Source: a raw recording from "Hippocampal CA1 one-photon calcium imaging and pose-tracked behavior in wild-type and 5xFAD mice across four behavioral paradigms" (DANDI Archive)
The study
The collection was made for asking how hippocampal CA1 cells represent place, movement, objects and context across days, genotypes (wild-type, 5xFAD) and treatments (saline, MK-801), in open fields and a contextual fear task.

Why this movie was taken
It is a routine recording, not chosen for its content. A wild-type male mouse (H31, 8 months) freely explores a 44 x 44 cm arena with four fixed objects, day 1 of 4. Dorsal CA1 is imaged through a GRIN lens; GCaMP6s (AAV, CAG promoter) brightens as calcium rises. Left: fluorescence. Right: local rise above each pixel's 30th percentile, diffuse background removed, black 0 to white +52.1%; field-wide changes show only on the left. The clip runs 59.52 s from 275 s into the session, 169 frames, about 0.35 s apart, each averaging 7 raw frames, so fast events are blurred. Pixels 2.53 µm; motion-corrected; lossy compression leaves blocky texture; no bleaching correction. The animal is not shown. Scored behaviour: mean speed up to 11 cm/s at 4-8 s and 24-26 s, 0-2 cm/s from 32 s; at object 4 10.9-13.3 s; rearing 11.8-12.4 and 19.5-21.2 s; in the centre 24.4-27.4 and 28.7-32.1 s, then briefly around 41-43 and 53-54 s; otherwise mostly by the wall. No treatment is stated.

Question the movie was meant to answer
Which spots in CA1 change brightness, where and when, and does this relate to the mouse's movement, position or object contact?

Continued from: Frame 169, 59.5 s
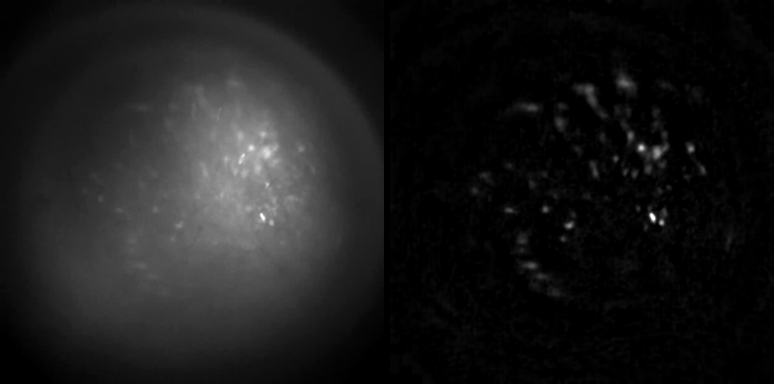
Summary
CA1 neurons, probably mostly pyramidal, integrate CA3 and entorhinal input and fire in bursts. Calcium enters during spikes, GCaMP6s brightens, and isolated signals here fall by half in about 1.5-3 s. Throughout the movie only a small, changing set of cells was strongly active. During the first run (4-8 s) new cells joined as earlier ones faded, and by 8.5 s a cell near the lower margin dominated. Around object 4 and the first rear (11.3-12.0 s) many cells brightened almost together, then activity narrowed. Further sets followed before the second rear (18.1 s), after it in one step (22.7 s) and around the centre visits (25-29 s). As the mouse slowed, a large elongated source was strong by 31.9 s, and just after the mouse stopped (33-34 s) came a recruitment at least as broad as at object 4. Through near-immobility the elongated source and a few others stayed active or re-brightened for seconds, and some earlier cells fired again. Focus shifts probably caused much of the smearing, haze and shared sharpening.

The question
The movie answers this partly. It shows which spots change and when: compact, soma-sized sources, mainly in the bright expressing region, with a few in the dimmer tissue. Compare 0.0, 8.5, 18.1, 32.9 and 59.5 s, where different sources dominate in both views. The link to behaviour is only suggestive. Recruitment coincided with running, object 4 and centre entry, but each was seen once or a few times. The image changed faster from frame to frame when the mouse moved faster, but tissue shift adds to that. Turnover continued at low speed (32-59.5 s), so running is not required. The upper cell jumped at 42.5 s between two centre visits, fired again by the wall at 46.8 s and declined through the next visit, so the centre alone does not drive it. Without the path, place cannot be separated from speed, posture or state.

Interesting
1. The elongated source stayed bright for over 27 s, shrinking to 37.9 s and growing again by 39.0 s. It could reflect repeated firing at one location or resting state, or an unhealthy, calcium-loaded cell. A source of the same shape and position in this mouse on day 3 switched on for only about 9 s and then faded, which favours firing over permanent loading. Place-specific CA1 firing during immobility is known [PMC11888600]. Persistence is certain; cause is not. Test: follow it across the session and all days, with tracked position and faster frames.

2. Broad recruitment accompanied the rear at object 4 (12.0 s) but not the second rear (19.5-21.2 s). A recruitment at least as broad came at 33-34 s with no rear or object, so neither is required. Stopping, a shared input or refocusing could contribute. In other work, synchronous CA1 ensembles were more frequent in immobility than in locomotion [PMC12517686]. Confidence is low. Test: compare many rears and stops with and without objects, using head acceleration and a calcium-independent reference.

3. Neighbouring sources often lit up together or in quick succession (7.4, 11.3, 15.2, 50.7 s). They could share input, or be one cell's parts or overlapping scattered light. Two-photon recordings found no clustering of CA1 place cells [PMC12933062], so overlap deserves weight. Confidence is moderate for the pattern, low for shared input. Test: source extraction with shuffled controls, then two-photon imaging.

